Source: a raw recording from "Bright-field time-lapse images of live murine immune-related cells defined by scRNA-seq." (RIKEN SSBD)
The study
The depositors filmed single live mouse cells in bright field, then isolated each with an automated cell picker and profiled it by single-cell RNA sequencing, which gave its type. One set covers three cell lines (T cell, leukemia, hematopoietic progenitor); another covers primary blood CD4+ T, CD8+ T and B cells.

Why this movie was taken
It is one of many recordings in a collection pairing label-free movies with sequencing-defined cell types; it was not chosen for a particular event. This cell was typed as the hematopoietic progenitor line; the lines were apparently imaged as a mixture (inferred from the file name). Greyscale transmitted light, one focal plane, Nikon Ti2-E, 20x objective. Brightness is optical contrast and depends on focus; there is no reporter. 30 frames, 1 min apart, 0 to 29 min. The field is a 32 x 32 µm crop, enlarged 4x (bicubic) to 0.08 µm per pixel, with fixed contrast and no frames dropped or averaged. The crop appears re-centred on the cell each frame (inferred), so travel across the dish cannot be read. Any other cell in view would be of unknown type. No treatment or stimulus is recorded; medium, temperature and substrate are unknown.

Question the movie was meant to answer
No specific question is stated for this movie; in general, what do the shape, outline and internal texture of a live cell of this type look like, and do they change over 29 min?

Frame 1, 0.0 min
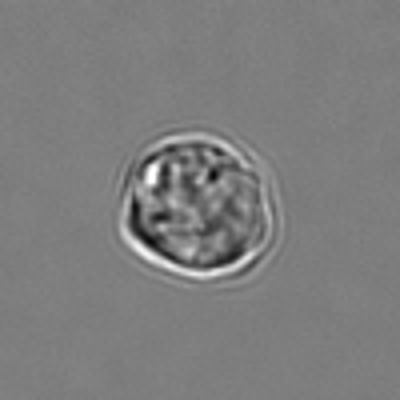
This is a single mouse hematopoietic progenitor-line cell, a proliferating blood precursor that normally grows in suspension or only loosely attached. Cells like this usually have a large nucleus in a modest cytoplasm filled with mitochondria, vesicles and granules. Beneath the membrane, an actomyosin cortex holds the cell round against its internal pressure, and local changes in cortical tension or actin assembly can produce blebs, ruffles or a leading edge. With no stimulus recorded, the movie samples baseline behaviour: how far the cortex reshapes the cell and its organelles rearrange in 29 minutes, before sequencing identifies the cell.

At the start the cell appears intact and unpolarised, about 12 µm across, with a continuous boundary and no uropod, extended pseudopod or cleavage furrow. Its cortex is not evenly curved: the outline is slightly angular, and the rim is fainter and doubled along one flank, perhaps a shallow, clear protrusion or an edge lying at a different height. The interior is coarsely textured, with a highly refractile body near the periphery, possibly a lipid droplet, granule or vacuole. A smoother area beside the faint flank, partly bounded by a thin arc, may be the nucleus, but without a label that is a guess. A single frame cannot show whether these features are moving.

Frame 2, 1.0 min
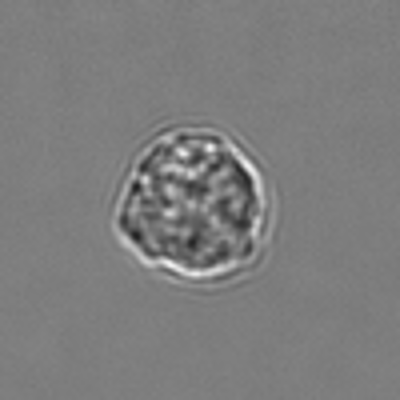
The cell is actively remodelling its surface while keeping its overall size, about 12 µm across. Within a minute the smoothly bowed lower cortex has gained a shallow notch between two gentle bulges, and the neighbouring corner has become more pointed. The upper part of the formerly faint, doubled flank now has a single crisp edge, so whatever shallow protrusion lay there has probably been withdrawn or has moved out of focus. Changes this local and fast fit uneven actomyosin tension and actin turnover, with small ruffles or low blebs forming and being pulled back, rather than swelling or shrinkage of the whole cell.

The cytoplasm also looks rearranged: the single highly refractile body is gone from view, and several smaller bright granules lie near the upper cortex. Organelle movement, slight rolling of a loosely attached cell or a focus shift could each explain this, so the body need not have broken up. The smooth area is no longer distinct, which weakens my guess that it was the nucleus.

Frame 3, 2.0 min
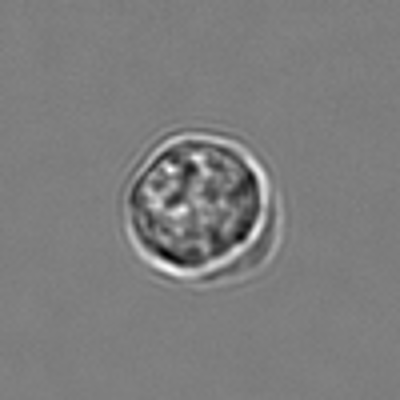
The progenitor has rounded up its main body while pushing out a clear, organelle-poor protrusion on one side. The notch and angular corners of a minute ago have smoothed out, and the body is slightly more compact, about 11-11.5 µm across, which fits more even cortical tension. A small focus shift could also make the rim look thicker and more continuous.

Along the lower flank, near the small bulge seen at 1 min, a thin-edged crescent now stands up to about 2 µm beyond the body. It is too wide and lopsided to be just the optical halo. Its smooth interior suggests cytosol without granules, as in a bleb, where membrane lifts off the cortex and pressure fills the gap. The sharp boundary still visible beneath it could be the old cortex, but a thin actin-driven lamella or ruffle would look similar.

Bright granules now sit mainly on the side away from the protrusion, but with possible cell rolling this is not yet evidence of polarity.

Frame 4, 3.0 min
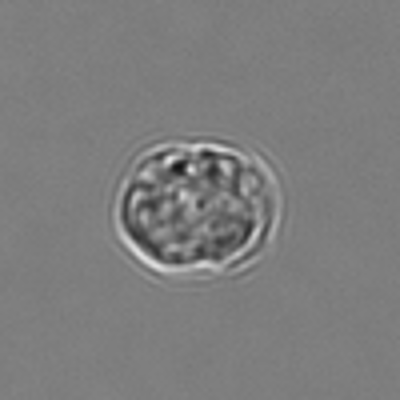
The cell is spreading its protrusion around the flank and starting to fill part of it with cytoplasm. The clear crescent has narrowed at its lower end, but its outer edge now reaches farther up the side. There the sharp inner boundary has faded, and small rounded bodies, probably vesicles or granules, lie where that boundary ran. Farther down, the double edge remains. This fits a bleb whose old cortex is breaking down in one sector, letting organelles in, while the membrane is drawn back in another. Blebs that travel around the cell this way are known in other rounded cells. A rotating cell carrying a ruffle could look similar.

The cell is now oval, about 13 by 10 µm including the protrusion, with shallow indentations on the top and bottom margins. These are probably local cortical contraction; with no ingression between them, they are not evidence of a cleavage furrow. The bright granules have shifted again, still without lasting polarity.

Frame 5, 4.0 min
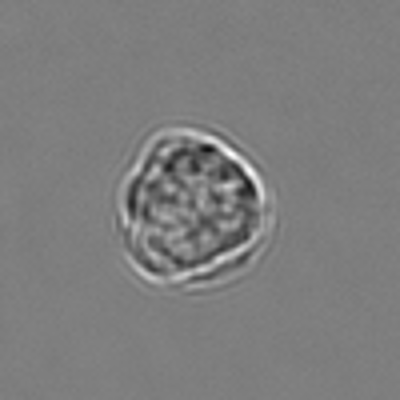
The progenitor has reshaped its whole body within a minute, from an oval to a rounded triangle about 11.5 by 12.5 µm. Two faces have flattened, and the opposite side has a shallow dent, which fits uneven cortical contraction that shifts around the cell while overall size hardly changes.

The clear protrusion persists but has moved: the upper flank, where it had spread and admitted small bodies, now has a single sharp edge, while a thin crescent lies outside the flattened lower face. This weakens my picture of a bleb advancing up the flank; retraction there with continued protrusion below fits better, though the cell could also have rolled partway round, carrying the same ruffle or bleb with it.

Below the dent, the cortex bulges outward, with a second boundary inside it. This may be another bleb or a membrane fold. The strongly refractile granules near the upper cortex are less conspicuous, so they have probably moved or left focus.

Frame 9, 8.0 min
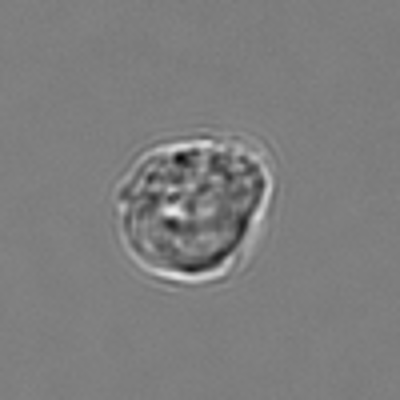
The progenitor kept renewing a clear protrusion on the same side, and briefly raised a margin on the other, before largely withdrawing the first by 8 min. The crescent widened at 5 min while the boundary beneath became patchy at its lower end, narrowed against the flank at 6 min as the body rounded up, and reappeared at 7 min as a cap and rim beside a pointed corner. At 7 min the opposite flank also carried a double edge, with 1-2 µm between its boundaries, so protrusion was no longer confined to one side. Now only a thin sliver bridges a shallow concavity on the first flank. Lasting about six minutes, the first crescent is long for one bleb, whose cycle in other cells takes roughly a minute (PMC4632591). Repeated blebbing at weakly anchored cortex, or a folding actin-rich ruffle, now seems likelier.

The cell is a slanted oval, about 12 by 11 µm, so reshaping still occurs without obvious growth or shrinkage. A small kink and only fine inner lines mark the opposite flank, and a strongly refractile body, probably a granule or vacuole, has appeared near the middle; rolling or focus could have revealed it. No stable leading edge or uropod has formed.

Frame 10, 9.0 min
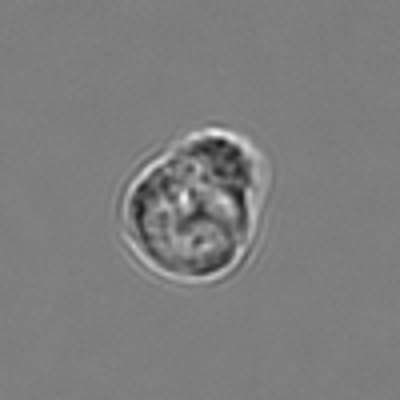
The progenitor has pushed organelle-filled cytoplasm into a broad lobe, its most distinct cytoplasm-filled protrusion so far. The lobe stands about 1 µm beyond the outline of a minute ago, near the corner toward which the cell was already elongated, and shallow shoulders on both sides now set it off. The cell is about 12.5-13 by 10.5 µm, no longer than before but slightly narrower. Dense granular material packs the lobe, unlike the clear protrusions before it. Contraction at its shoulders and flanks probably squeezed cytoplasm toward a weaker sector, though actin assembly could also have advanced it. A clear rim about 1 µm wide flanks the lobe, higher up than the 8 min sliver, so membrane activity continues on that side.

The opposite kink has smoothed out. A refractile body again lies near the centre and could be the same organelle, although the rest of the interior has changed too much to follow it with confidence. Away from the lobe, a dark arc bounds a smoother rounded region with a small dark spot, possibly the nucleus and a nucleolus, but a vacuole or fold is also possible. Granular lobe and smooth rear would suggest brief polarity; rolling could also have brought this view into focus.

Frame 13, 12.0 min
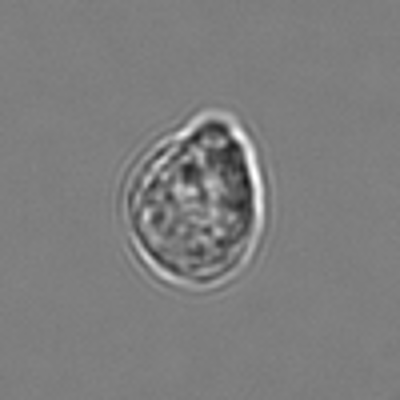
The progenitor has drawn itself out into a pear shape, lengthening to about 14 µm while staying about 11 µm wide. Most of the lengthening was complete by 11 min, when the cell was already an oval of about 14 µm; the last minute narrowed one end rather than stretching the body further. The broad lobe of 9 min flattened at 10 min. By 11 min a clear cap covered that end, and clear margins 1-1.5 µm wide ran along the active flank, around the base and up the opposite flank, so thin protrusion nearly encircled the body. By 12 min the active flank has a single crisp edge and the end has narrowed to a blunt tip about 4 µm wide, filled with cytoplasm and a small oval vesicle-like body. Probably the flank membrane was drawn in or refilled while cortical contraction at the tip's shoulders pushed cytoplasm into it.

The opposite flank keeps its double edge, as it did in part at 7 min, so membrane activity is again not confined to one side. Protrusion at the same end at 9, 11 and 12 min strengthens the case for brief polarity, but with travel hidden, the tip could be a front or a uropod-like rear. The smooth region seen at 9 min was lost by 10 min, which weakens my nucleus guess.

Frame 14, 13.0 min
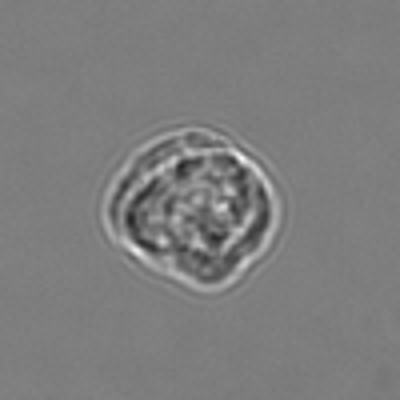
The progenitor has lost its narrow tip within a minute and now extends clear, organelle-poor margins on two sides. The double edge on the flank opposite the usual active one has widened to about 1.5-2 µm and continues over the end where the tip stood. A second pocket has reopened low on the original active flank, outside a sharp, nearly straight inner boundary. Between them, the base projects as a blunt corner containing some granular material.

Membrane has probably lifted from, or ruffled beyond, two stretches of cortex while contraction relaxed at the tip's shoulders and cytoplasm flowed back. The cell is now about 13.5 by 12.5 µm, a somewhat larger projected area. Thin margins or flattening could account for that without growth.

Loss of the tip weakens the case for polarity: this looks more like multidirectional protrusion. Rolling could instead have turned the tip out of view or toward the base.

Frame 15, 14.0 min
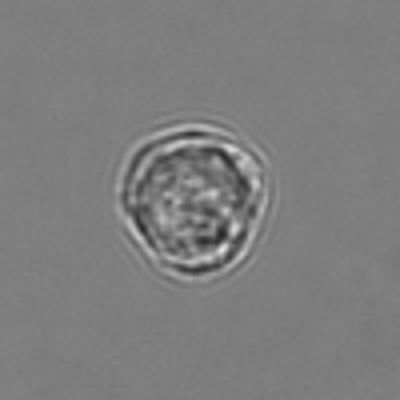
The progenitor has rounded up and become more compact, shrinking from about 13.5 by 12.5 µm to roughly 12 µm across as its blunt basal corner was drawn in. A more even cortical contraction probably pulled the cytoplasm back toward a sphere. The cell may have become taller, so the smaller projected area need not mean lost volume.

Its margins have not simply collapsed. The wide pocket opposite the usual active flank has narrowed to a rim about 1 µm wide, and a similar clear band now follows the base where granular cytoplasm projected a minute ago. On the upper part of the original active flank, bright granules or vesicles lie between the inner boundary and the outer edge, so that sector is not organelle-free. Low blebs or a folded ruffle could give this nearly encircling margin, but a focus shift could strengthen such concentric edges. The round inner outline might even be a large nucleus. The compact shape further weakens the case for lasting polarity.

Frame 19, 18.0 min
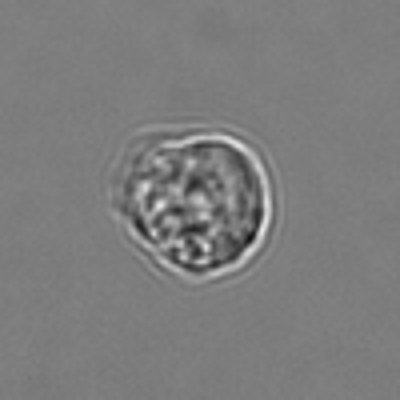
The progenitor cleared most of its encircling margin and concentrated protrusion on the flank opposite the one active early on. By 15 min the basal pocket had closed to a single edge, and the original active flank, which briefly bulged, was crisp by 16 min. The opposite margin persisted: a layered crescent at 15 min, a narrower band on the upper part of that flank at 16 min, then a faint crescent widening to about 1.5 µm at 17 min while the body inside it rounded to about 11 µm. By 18 min it stands about 2 µm out, so it grew over two minutes rather than reopening at once. At 15 min its inner boundary joined the cell's outer edge at both ends, so that line is probably body cortex, which weakens the large-nucleus reading at 14 min.

Beneath the faint, probably thin protrusion, the inner boundary has now become patchy and bright granules reach it, so cytoplasm may be entering, as at 3 min. Granules crowd this side and the base, leaving the far side smoother. Several minutes of activity on one flank suggest renewed polarity, or a persistent ruffle carried round by rolling.

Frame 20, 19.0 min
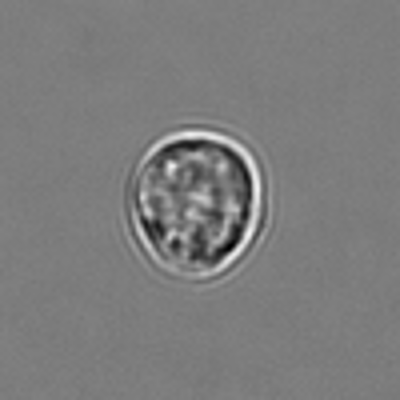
The progenitor has withdrawn its flank protrusion within a minute and rounded into a compact, smooth egg shape, about 10.5 by 12 µm, compared with nearly 13 µm across including the protrusion at 18 min. A single edge now bounds that flank, with granules lying close beneath it. Cytoplasm may have begun to enter the protrusion, but filling it should have widened the body; the body is instead narrower, so retraction is likelier. Probably a rebuilt actomyosin cortex drew the membrane in and evened out tension. Rolling could also have turned the ruffle above or below the focal plane, and focus may add to the thicker rim.

The base tapers to a blunt end with a fainter edge, perhaps a thin or newly forming margin. Granules are now scattered across the cell and the smoother far side is no longer distinct, so the renewed polarity I suggested at 18 min did not last in this view. The smaller outline does not show volume loss, since the cell may have become taller.

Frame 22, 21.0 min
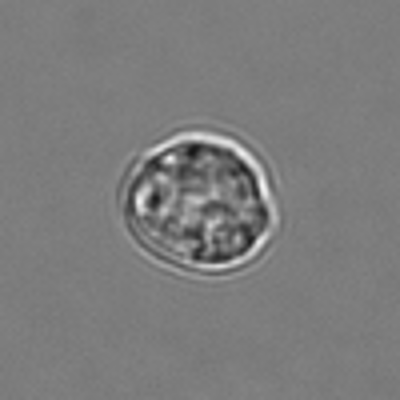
The progenitor ended its compact phase by widening sideways, mostly in the last minute. At 20 min the tapered base had rounded off with a crisp edge, so the new margin I suspected there did not develop, while a slight dent appeared low on one flank. By 21 min the cell had changed from an upright egg to a sideways oval, about 12.5 by 11 µm. A blunt, cytoplasm-filled corner now projects just below the dent, and the opposite side bulges beneath a shallow shoulder. Uneven cortical contraction probably squeezed cytoplasm toward both sides.

Below that bulge, the edge has split into fine layers about 1 µm deep, which fits a new low bleb or folded ruffle. A refractile granule near the upper margin stays in roughly the same place throughout, so real reshaping is likelier than a large roll. Nearby, two bright spots at 20 min give way to a bright crescent around a dark centre, perhaps one vacuole or clustered granules. Protrusion on two sides again argues against stable polarity.

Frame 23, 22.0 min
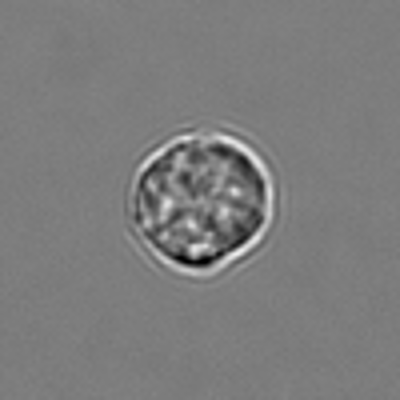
The progenitor has drawn in both sideways projections within a minute and rounded to about 11 by 11.5 µm, from 12.5 by 11 µm. The blunt, cytoplasm-filled corner and the dent above it have merged into a smooth flank, and the layered margin on the opposite side is now mostly a single edge. That low bleb or ruffle was therefore short-lived in this view. Cortical tension probably evened out and pushed cytoplasm back into the main body, which may also have become taller.

The rounding is incomplete: the base forms a shallow blunt point beside a flattened face, with a refractile body just inside it, and the rim is faint over a short stretch at the top. That gap could be a small membrane irregularity or an edge out of focus.

The granule near the upper margin and the crescent around a dark centre are gone, and bright granules are scattered. Rolling or a focus change may therefore contribute to this step, even though real reshaping seemed likelier through 21 min.

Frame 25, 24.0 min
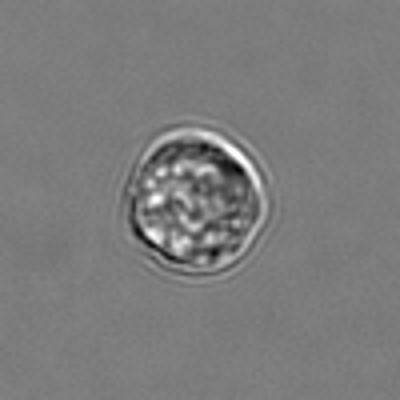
The progenitor has stayed compact for two minutes, at about 11 by 11.5 µm, with cortical remodelling now limited to shallow dents and corners. By 23 min the blunt basal point had rounded off and the faint gap at the top had closed into a continuous edge, so neither lasted. A fine layered margin, well under 1 µm deep, lay along the base then. By 24 min a rounded corner above a flattened face had formed on one lower flank and a slight notch on the other, probably from local contraction under fairly high, even cortical tension. No wide clear protrusion has reopened.

Granules crowded one flank and the base around a smoother centre at 23 min, possibly the nucleus. At 24 min that flank still holds the brightest granules, but short curved structures cross the centre; these could be elongated organelles or vesicle edges. The rim is now bright above and dark below, suggesting tilt or a focus change, so organelle rearrangement is uncertain.

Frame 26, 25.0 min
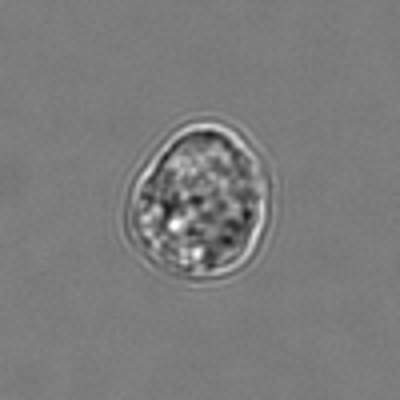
The progenitor has ended its compact phase by drawing one end into a blunt dome, becoming an egg about 11 by 12.3 µm. The upper margin, broadly rounded a minute ago, has narrowed and moved slightly outward, while one flank beside it has straightened and meets the wider body at a shallow shoulder. Contraction around the dome's sides probably squeezed cytoplasm toward the tip, as in the larger lobe and pear shapes at 9 and 12 min. The flattened lower face and the notch of 24 min have rounded out, so both were brief. A short stretch of the opposite flank has a faint, interrupted edge, perhaps a small membrane fold or a new bleb starting.

Fine-textured material fills the dome, while the brightest granules lie in the wider half, mostly on the flank and base where they clustered before. That hints at front-rear sorting, but the curved central structures have vanished and the rim contrast has evened out, so tilt or focus may contribute.

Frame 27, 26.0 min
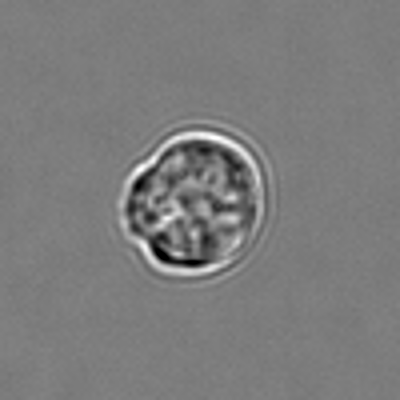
The progenitor has drawn in its dome and pushed a broad, cytoplasm-filled lobe from the neighbouring flank, where the brightest granules lay a minute ago. The lobe is about 6 µm wide at its neck, stands 1-2 µm out and contains textured material and a small round dark body. Its upper notch lies close to the earlier shoulder, so contraction there probably deepened and, with a new indentation below, squeezed cytoplasm through a weaker stretch of cortex. Both notches are on one flank, so this is not a cleavage furrow. Overall the cell is now about 11.6 µm in each direction.

Along the base beside the lobe, a dark, smooth band separates a thin inner line from the rim, perhaps a shallow organelle-poor pocket, though the stronger rim suggests that focus contributes. The opposite flank's interrupted edge is now continuous, so no bleb grew there. The brightest granules have given way to short streaks, and protrusion has switched to the formerly granule-rich side, which weakens the front-rear sorting I suggested at 25 min.

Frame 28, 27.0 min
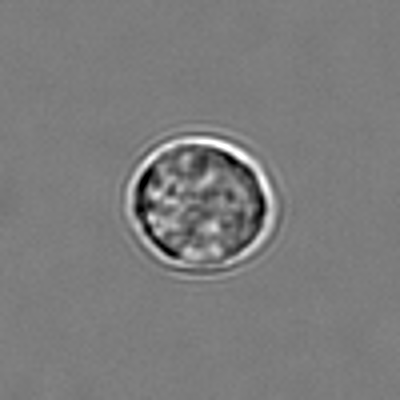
The progenitor has taken back its broad lobe within a minute and rounded into a smooth oval, about 12 by 10.4 µm. Both notches have vanished along with the lobe, so the constrictions probably relaxed as cortical tension evened out and the lobe's cytoplasm rejoined the main body. The lobe was present only at 26 min, so it lasted less than two minutes, and the missing notches further argue against division. The outline is only about 2-5% smaller in area, a difference that focus alone could produce, so this was mainly a change of shape and gives no evidence of lost volume. Only a slight flattening remains on the upper flank opposite the former lobe.

At the base, two bright granules now lie close under a thin rim where I suggested a clear pocket. Similar dark segments line the rim on both flanks, so that band may have been largely a focus effect. Bright granules again crowd the former lobe's flank and the base, while the opposite half is finer textured. This recurring asymmetry may be real, but the shape shows no polarity.

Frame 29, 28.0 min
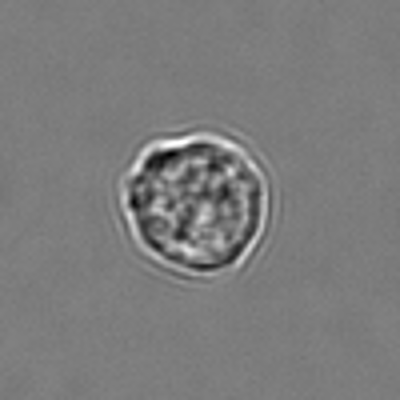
The progenitor has broken its smooth oval into a shallowly scalloped outline, about 12 by 11.3 µm, as uneven cortical contraction returned within a minute. A shallow dent now sits between two low bulges on the upper margin, and the lower flank opposite the former lobe has flattened into a straight face ending in a blunt corner at the base. Several small contractile patches acting at once would fit this better than one dominant squeeze, and no wide clear pocket has opened.

The former lobe's flank again bulges slightly, under a faint rim, with mottled material reaching the edge. That may be the same weak stretch of cortex giving way, or a small ruffle partly out of focus. The projected area is only slightly larger than a minute ago, by less than a tenth, so the cortex is mainly redistributing cytoplasm. A small change in cell height or focus would cover the difference without any change in volume.

Bright granules remain at the base but are also scattered toward the opposite flank, which weakens the recurring asymmetry I suggested at 27 min; the altered rim contrast means tilt or focus may contribute.

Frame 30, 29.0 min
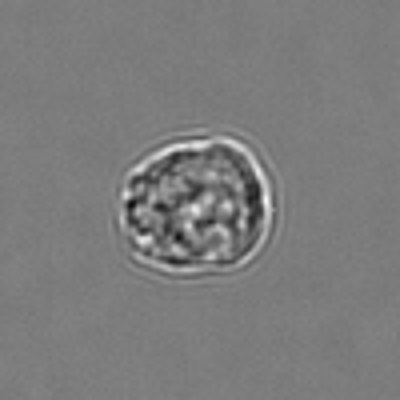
The progenitor ends the recording by squeezing its scalloped outline into a blunt, lopsided oval, about 11.8 by 10.6 µm, with nearly unchanged projected area. The dent and two low bulges of a minute ago have given way to a long, sloping face that meets a rounded shoulder at a small kink. The straight lower face has rounded out, and the base now has a shallow dent. Contraction has probably shifted to these new stretches of cortex.

The former lobe's flank has become a broader, blunt end. Its rim is faint and interrupted, and a bright granule and textured cytoplasm reach almost to the edge. This modestly supports a recurrently weak stretch of cortex there, though a thin or tilted edge would look similar. A curved bright border around a greyer centre near the base may be a vacuole, newly in view.

Over 29 minutes, the cell repeatedly reshaped within a minute, with no sustained polarity, division or clear growth.

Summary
This hematopoietic progenitor-line cell holds a rounded shape probably through balance between internal pressure and an actomyosin cortex. Uneven contraction or weak membrane anchoring would then let clear blebs or cytoplasm-filled lobes form, although actin-driven ruffles could look similar.

From 2 to 8 min, the cell repeatedly extended an organelle-poor crescent from one flank, joined at 7 min by a margin on the opposite flank. It pushed out a granular lobe at 9 min, was nearly encircled by clear margins and about 14 µm long by 11 min, and narrowed to a pear at 12 min. Loss of the tip by 13 min, with wide clear margins on two sides, was its largest reshaping. The margins nearly encircled it again at 14 min, then became concentrated on the opposite flank, widening from 17 to 18 min. By 19 min the cell had withdrawn this protrusion and become compact.

Later changes were mostly dents, corners and cytoplasm-filled projections: a sideways oval at 21 min, near-round at 22-24 min, a dome at 25 min and a short-lived lobe at 26 min. The cell ended as a lopsided oval, without division, lasting polarity or clear growth.

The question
The movie answers the question partly. Outline and shape are clear: this cell is about 10-14 µm across, rounded but irregular, and visibly reshapes within a minute. Frames at 0, 8, 18, 24 and 29 min show angular, oval, crescent-bearing, compact and lopsided forms; those at 9, 12 and 26 min show the clearest lobes and tip.

The interior is coarse, with refractile granules or vacuoles. Its pattern after one minute resembles itself little more than after eleven, so individual organelles can seldom be followed. Transport cannot be separated from rolling, tilt or focus, and the nucleus is never identified securely. Among three other recordings of the same line, one cell also raised clear crescents for about six minutes, while the other two showed none in the frames examined and mainly made dents, corners and cytoplasm-filled lobes. The clear margins are therefore not unique to this cell, but not constant in the line. These few cells cannot show what distinguishes it from the T-cell and leukemia lines.

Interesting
1. The cell made wide, clear protrusions until 18 min, but none reopened afterwards. Membrane-cortex attachment may have strengthened, or protrusions moved out of focus: average rim contrast rose by about a fifth after 18 min. In the other crescent-forming cell, the rim was also weaker while the margins were present, so flattening or a focus change could link the two. Confidence in the visible shift is moderate, in its cause low. Membrane and F-actin reporters, active ezrin imaging and z-stacks in many cells would test this.

2. One flank held a clear margin at 7 min and for most of 11-18 min, a lobe at 26 min and bulged again at 28-29 min, often with granules nearby. It could be a persistently weak cortical patch or weak polarity. Confidence is low because rolling could change which surface is seen. Cells gently held in place, with cortical myosin and organelle labels, could show whether the same patch recurs.

3. The projected area averaged about 5% less after 18 min than before, as the thin margins disappeared. Loss of flat protrusions and a taller body seem likelier than lost volume, but confidence is low because focus alters the measured edge. Three-dimensional volume imaging with and without a myosin inhibitor would separate these.

